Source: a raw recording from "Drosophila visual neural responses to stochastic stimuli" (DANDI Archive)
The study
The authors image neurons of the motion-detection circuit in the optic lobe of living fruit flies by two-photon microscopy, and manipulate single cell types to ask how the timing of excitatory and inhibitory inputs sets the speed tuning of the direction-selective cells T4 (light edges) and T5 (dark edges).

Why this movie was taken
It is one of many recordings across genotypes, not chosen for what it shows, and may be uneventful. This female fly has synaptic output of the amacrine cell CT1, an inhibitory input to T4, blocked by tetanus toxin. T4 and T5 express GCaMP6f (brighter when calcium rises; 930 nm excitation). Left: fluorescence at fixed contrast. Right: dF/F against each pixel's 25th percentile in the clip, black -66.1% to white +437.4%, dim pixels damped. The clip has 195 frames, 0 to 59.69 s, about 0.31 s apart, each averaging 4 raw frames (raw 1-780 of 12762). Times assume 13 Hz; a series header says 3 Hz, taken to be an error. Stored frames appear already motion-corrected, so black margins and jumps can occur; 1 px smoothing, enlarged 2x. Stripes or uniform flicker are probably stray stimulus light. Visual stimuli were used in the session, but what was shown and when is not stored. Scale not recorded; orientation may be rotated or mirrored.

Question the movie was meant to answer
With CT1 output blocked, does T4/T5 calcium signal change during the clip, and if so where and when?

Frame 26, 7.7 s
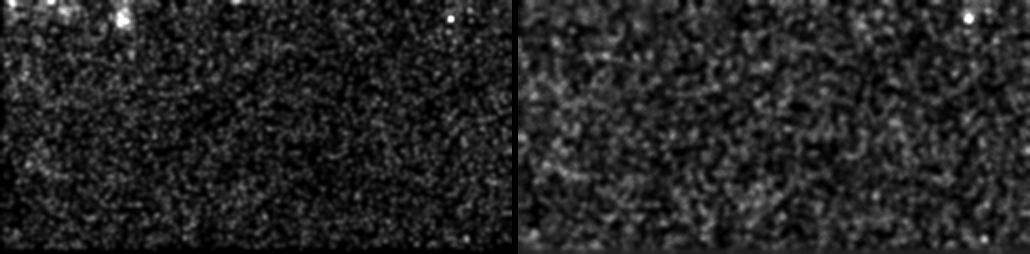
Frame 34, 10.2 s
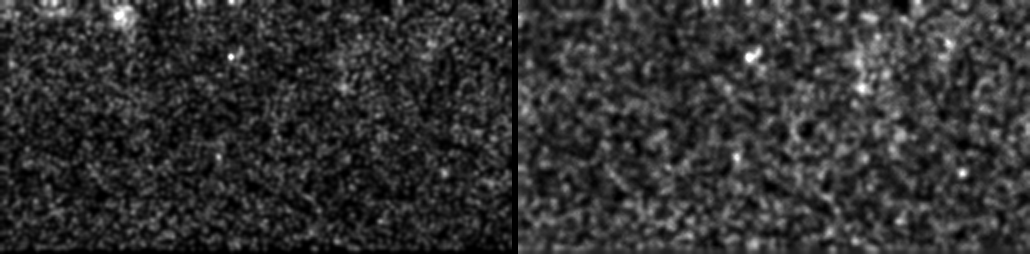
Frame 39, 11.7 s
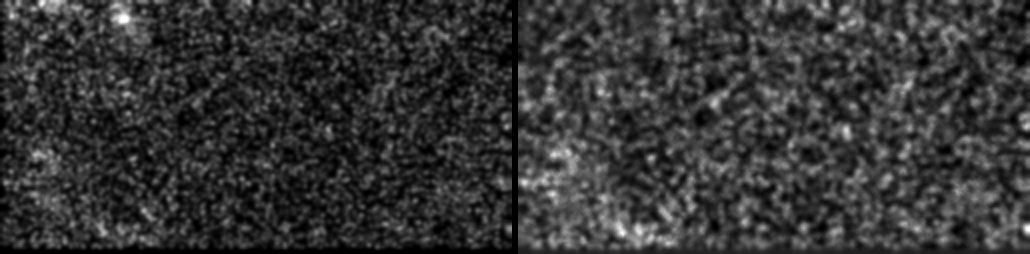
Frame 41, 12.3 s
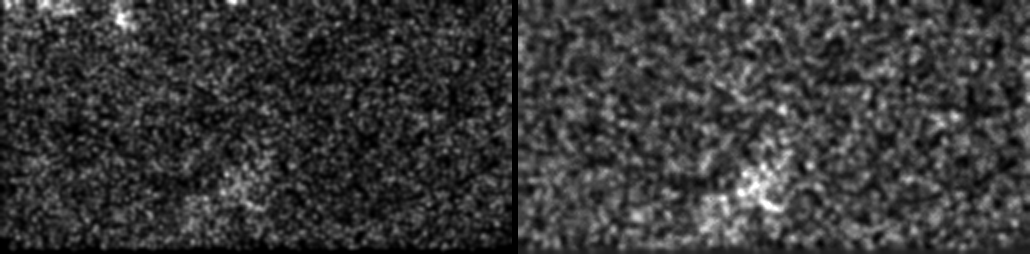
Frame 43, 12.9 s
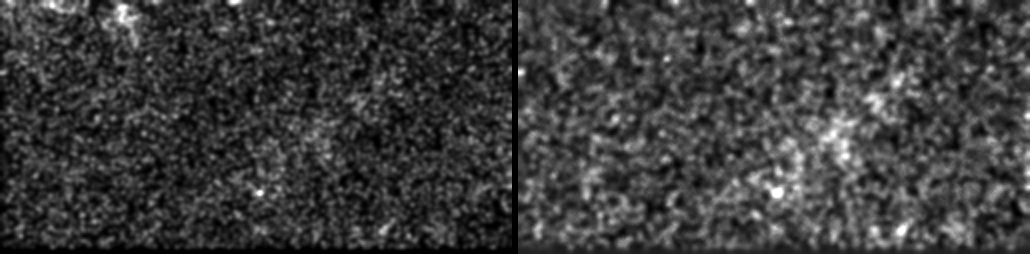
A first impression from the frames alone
A slow light-onset response on the opposite-direction strip creeps against the sweep that follows it. At 8.0-10.8 s T4/T5 calcium rises at the far corner and creeps toward the cluster's side. The 10.2 s and 58.8 s patches lie roughly where the 33.2 s sweep is strongest, on the strip of the inward direction. The strong sweep that follows at 11.4 s, within the same rise of the background glow, runs the other way on the neighbouring strip. One edge crossing one retinotopic map should not drive opposite-directed travel in two arrays in succession. The notes report no such prelude before the falling-glow sweep at 23.7 s, so it may be specific to light increments. Possible explanations: a second edge or reflection on the display, an edge direction with a component along a third axis, an array with a different map, or T4 cells answering non-preferred light motion because CT1 inhibition is lost. The last is a guess that needs controls.

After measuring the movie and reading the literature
Early opposite-going activity while edge seems far away
In this one fly, a corner of the motion map lights up about three seconds before the main wave, in both cycles seen, and activity moves the opposite way; stray light from the far half of the display is the likeliest but untested cause.

First, what failed or could not be run. The stimulus code and display geometry are not stored, so the cause is untested. A late dark echo, which a reflection should produce after the second dark edge, was looked for in this fly and not found. Opposite travel was not established in any of five other movies.

T4 cells should signal a light edge when it crosses their patch of visual space in their own direction. Here, in 2 of 2 onsets of one light edge in one fly, a corner of the map becomes active about three seconds before the main wave, and the activity moves against that wave.

That part is real. The corner patch is about twice the largest quiet-period blob, and the same pattern recurs one cycle later (r 0.79 in the right half of the field). It lies where the reverse light and dark sweeps begin. Timing at fixed points is ordered in both cycles, over about four frames, while a fixed bright cell hardly moves; averaging four raw frames or registration cannot make that. Two bright sites dominate, with a weak gap between them, so 'creep' is generous. Nothing precedes the dark edge of the same direction (0 of 1).

Timing suggests the cause. The stray glow rises in two humps. In one direction the prelude fills the first and the wave the second; in the reverse direction the wave falls in the first. I infer that each hump is one half of the display and that the prelude occurs while the edge is on the far half. The same laboratory's rig, described elsewhere, wraps 270 degrees (PMC10522332). A reflection onto the dark near screen would explain site, direction and the missing dark prelude, but not the missing dark echo. I put stray far-half light at about 50%, and a local light-onset response at 25%; both driver controls show static onset activity, after both edge directions.

The CT1 guess is weak but not excluded. A Tm3 slowpoke RNAi fly with CT1 unblocked has a light-only prelude at its own reverse-entry site, but its travel does not survive noise resampling and has opposite sign in the second cycle. That fly also shows late light activity that the reflection does not predict. The other usable CT1-blocked fly has no separable prelude.

Blocking C2 or C3 unmasks light-onset responses in T4 (PMC13211874). What remains new is only an ordered, opposite-going prelude in one fly. The source paper could not be opened. I keep 'artefact' as the likeliest class, as an inference and not a demonstration.

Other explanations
1. Local light-onset response of T4 to rising luminance, with unequal latencies across sites (about 25%). For: static onset activity in both driver controls; two sites dominate here; failed dark echo is no problem for it. Against: ordered timing in both cycles; absent as a separate event at onset of light edge 2, though that sweep begins at once there and could hide it.
2. T4 answering non-preferred light motion because CT1 inhibition is lost (about 10%). For: travel is established only in this CT1-TNT fly. Against: the other usable CT1-TNT fly shows no separable prelude; a light-only prelude exists with CT1 unblocked; the middle of the strip is weak (z -2 to 4 at frames 42-45) when the direct edge passes. One or two flies per genotype in different planes cannot decide this.
3. Programmed second edge or other stimulus component (about 10%). Not testable without stimulus code.
4. Vertical-motion cells or another map (about 3%): the site lies on the strip used by light and dark edge 2.
5. Binocular overlap or view around the back (about 2%): the site is the last reached by the direct sweep; an edge going round the back would move in the direct sense.
6. Noise, drift or averaging: effectively excluded.

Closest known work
Nearest: PMC13211874 (opened by passages). Controls hardly respond to full-field flashes; blocking C2 or C3 makes T4 respond strongly to light onset, and C2 block raises non-preferred T4 responses. Same: light-only T4 activity without direct preferred motion. Differs: other cells blocked, flashes rather than an edge; CT1 only discussed as a suggested source of null suppression. Left as new: an ordered, opposite-going prelude to a moving light edge, 2 of 2 onsets in one fly, cause unknown and perhaps optical.
PMC10522332 (opened by passages): same laboratory's rig, three screens over 270 degrees; ROIs classed by light and dark edges. It states that filters stop stimulus light leaking into the images; no prelude in passages read.
PMC5582866 (opened by passages): preferred enhancement and null suppression in all T4/T5 subtypes, selectivity about 0.8; no prelude.
PMC8371135 (opened by passages): CT1 carries ON information to T5; no such event.
PMC4663970 (opened by passages): modelling, not useful.
PMC11025907 (not opened): insect display, abstract only.

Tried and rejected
Noise, drift: rejected. Third site: rejected by kymographs. Mere hand-over between two static sites: weakened by ordered timing at fixed points in both cycles, though two sites dominate. My earlier claim that the Tm3 fly shows opposite travel: withdrawn after noise resampling. My earlier claim that every prediction of the reflection held: withdrawn, because the late dark echo is missing. CT1 loss as a necessary cause of a light-only prelude: rejected by the Tm3 fly; of the travel: not decided. One centroid loop failed on a script error and was rerun. Later repeats in the 12762-frame recording: not testable, only raw frames 1-780 available. The pictures are averages of 4 raw frames, smoothed, in a single plane, so timing is good to about 0.3 s; averaging cannot create an order spanning about 4 frames twice. The fixed 60 s excerpt limits the count to two.

